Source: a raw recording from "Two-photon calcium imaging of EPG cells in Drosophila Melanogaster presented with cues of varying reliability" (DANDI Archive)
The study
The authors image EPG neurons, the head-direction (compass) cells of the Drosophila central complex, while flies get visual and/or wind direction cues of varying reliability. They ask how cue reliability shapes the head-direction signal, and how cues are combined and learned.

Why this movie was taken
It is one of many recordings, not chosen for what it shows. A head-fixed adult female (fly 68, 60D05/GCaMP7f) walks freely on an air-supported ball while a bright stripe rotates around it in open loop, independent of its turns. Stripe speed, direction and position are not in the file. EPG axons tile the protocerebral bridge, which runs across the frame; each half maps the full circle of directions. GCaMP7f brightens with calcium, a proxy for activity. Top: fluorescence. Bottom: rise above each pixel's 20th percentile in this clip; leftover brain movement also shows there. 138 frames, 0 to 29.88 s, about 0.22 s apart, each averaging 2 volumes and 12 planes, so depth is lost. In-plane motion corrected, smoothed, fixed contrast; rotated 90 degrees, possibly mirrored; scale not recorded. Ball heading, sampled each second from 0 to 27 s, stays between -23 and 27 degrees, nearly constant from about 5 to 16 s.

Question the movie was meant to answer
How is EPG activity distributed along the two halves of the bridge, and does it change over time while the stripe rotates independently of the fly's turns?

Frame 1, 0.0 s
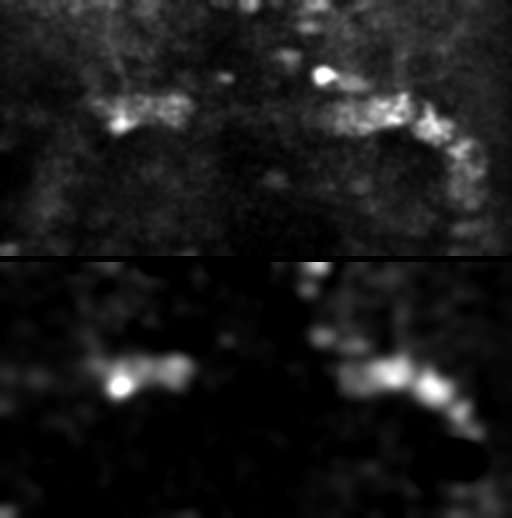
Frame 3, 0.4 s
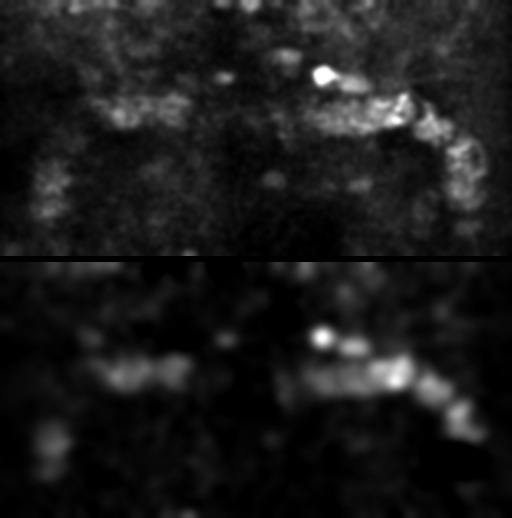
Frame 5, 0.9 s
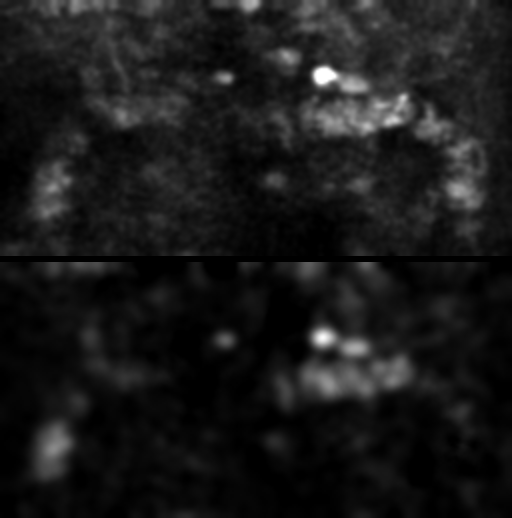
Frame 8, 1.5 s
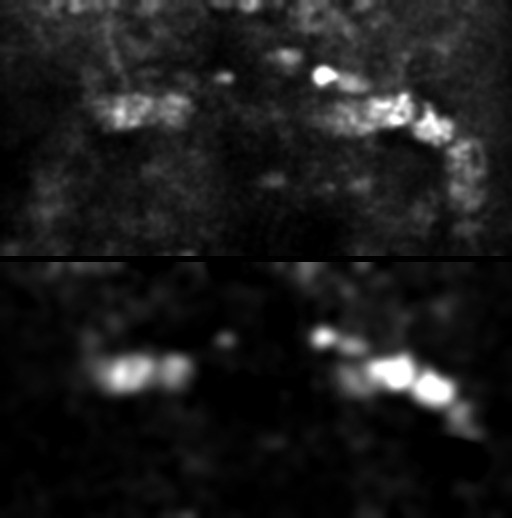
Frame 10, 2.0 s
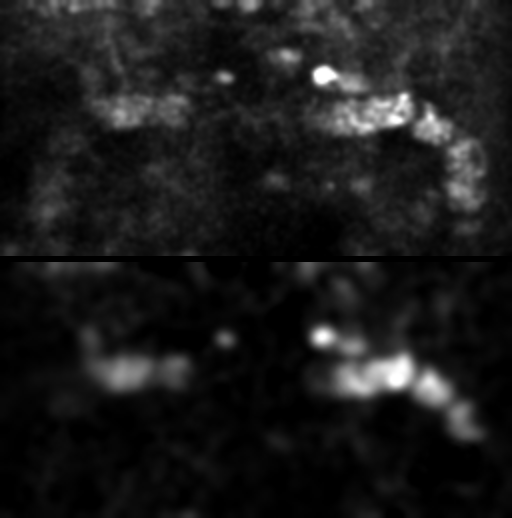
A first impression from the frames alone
The bump's avoided sector moves to the opposite side of the ring while the beat is kept, as if a slow static input were added to a rotating one. Seen: at 0-2.4 s activity swings over the medial side (broad medial axons at 0.9 and 2.4 s) and the far-lateral end adds little. At about 5-8 s, and again at 27.9-29.9 s, the lateral side carries the swing and the medial axons are almost silent (5.9, 28.1, 29.0, 29.9 s). Between about 9 and 27 s the bump mostly makes full laps. Mid-bridge still pulses about every 1.9 s throughout. Inference: the swings are not one repeated failure over one bad arc of the circle. If the bridge activity is a rotating stripe-driven vector plus a slowly changing static vector (remembered heading, self-motion or another cue), the bump laps when the rotating part is larger and swings on the static vector's side when the static part is larger. This predicts one beat with changing winding number. A stripe that reverses, or bridge-wide depth drift, are alternatives.

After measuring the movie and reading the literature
Compass bump's skipped sector crosses the ring
In one 30-second recording of fly compass neurons under a circling bright stripe, activity kept a 1.9-second beat, but the part of the compass it skipped on each beat moved to the opposite side, and at other times it skipped little.

What could not be tested comes first. Stripe position is not in the file and there is no calcium-independent channel. The proposal's sharpest prediction, that the bump laps whenever the rotating part exceeds the static part, largely failed: 5 of 13 such cycles barely wound, although both cycles with a larger static part did swing.

What is seen is simpler. In the main movie the bridge beats at 1.92 s for 30 s, with stripe-locked phase largely kept (coherence 0.94). In the first cycles the far-lateral and midline glomeruli are nearly skipped; from about 6 to 9 s, and again in the last cycle, the middle ones are. The skipped sector has moved to the opposite side of the compass. This is clear in 1 of 5 open-loop movies. Rocking at the beat is clear in 2 of the 4 others, probable in 1 and absent in 1; the closed-loop movie has no such beat.

It is neural. The two halves are separate places but report the same directions. Their skipped sectors agree within one segment in 12 of 15 cycles, and their slow changes match by direction (r = 0.79 at a one-segment offset).

Projection and averaging matter for part of the claim. Each frame averages two volumes, about 0.22 s or 40 degrees of stripe travel, so a quick return and a completed lap look alike, and two places lit in one frame may be one bump moving. Winding numbers change with normalisation. Averaging 12 planes loses depth, and the clip is half a 60-s block. None of these would move the skipped sector in matching directions in both halves.

The cause is inferred. A single bump pulled by the stripe and held by something else is the best account. Orbits go forward in 15 of 15 cycles, which speaks against reversal, but they are flattened rather than circular, against a plain sum of vectors. The fixed-size bump that explains flattening in swings predicts rounder laps than are seen. In another recording of the same fly, forward and backward parts are nearly equal, which could look like reversal; there the held direction stays put in 12 of 12 cycles while the fly turns nearly 190 degrees, so it is not simply integrated turning. A bump slipping behind a fast stripe remains a strong rival, because the swing centre creeps forward early in the movie.

The nearest paper I opened is a model in which a bump oscillates between a fast cue and another signal (PMC11365315). What is left is one recorded example of the skipped sector changing side. Extended Data Fig. 7 of the source could not be seen.

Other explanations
1) Slipping bump: persistent, too weakly pulled by a fast stripe (about 35%, inside the 65% above). For: the swing centre creeps forward over 0-9.6 s, in the stripe-locked direction. Against: 15982111 keeps one sector for about 12 cycles; the centre jumps from 1.7 to 6.9 between the last two cycles. My slip simulation was averaged over 18 s and does not test single cycles, so it does not exclude this.
2) Stripe reverses (about 8%). Against: constant speed per block in Methods; orbit sense 15 of 15 forward. For: in 15982111 backward and forward parts are nearly equal, the backward one larger in 13 of 15 cycles, and orbit area is small. In the main movie winding about the orbit's own centre is 1.09, 1.18 and 0.87 in three swings but -0.11, 0.58 and -0.04 at 3.8, 7.7 and 9.6 s.
3) Projection, averaging or excerpting (about 15% for the lap/swing labels, about 3% for the skipped sector). See full report.
4) Depth or brain movement (about 3%): against, phase-matched changes in both halves.
5) Fixed bad arc of stripe path (about 5%): against, the sector moves half the ring at kept phase; assumes the stripe offset is constant, which cannot be checked.

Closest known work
Nearest opened: PMC11365315 (passages), a ring attractor model in which the bump fails to follow an external cue that is too fast relative to a self-motion signal and oscillates between the two. Same: one bump between a fast cue and another drive. Left as new: a recorded EPG example, in which the skipped sector changes side at one beat (1 movie).
PMC12321575 (opened): same neurons and data; cue weighting with slow cue jumps.
PMC5955911 (opened): winner-take-all versus combined response to two static inputs, place-cell model.
PMC5440168 (opened, open-loop terms not found).
PMC10291719 and PMC3866453 (abstracts only): cue integration as vector sum in an insect model; cue averaging in a rat model.
PMC5306390 (abstract only): spiking ring attractor model of the bridge.

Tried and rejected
Linear ring coordinate of 83 path samples: total forward laps 7.2-8.1 depending on normalisation, so I used eight segments per half; winding still varies between checks. Raised floor in the centre of a swing (R4 0.56 at 0 s, R8 0.57 at 5.8 s) as proof of a static second bump: rejected, a single broad bump rocking there also keeps it lit. Model fits to profiles: undecided. Dip in vector length as a sign of linear summing: rejected, calcium lag in a fast return gives the same. Slip simulation: averaged over too long a time to test one cycle. My earlier statement that swings occur when the static part is relatively large was withdrawn after counting cycles.

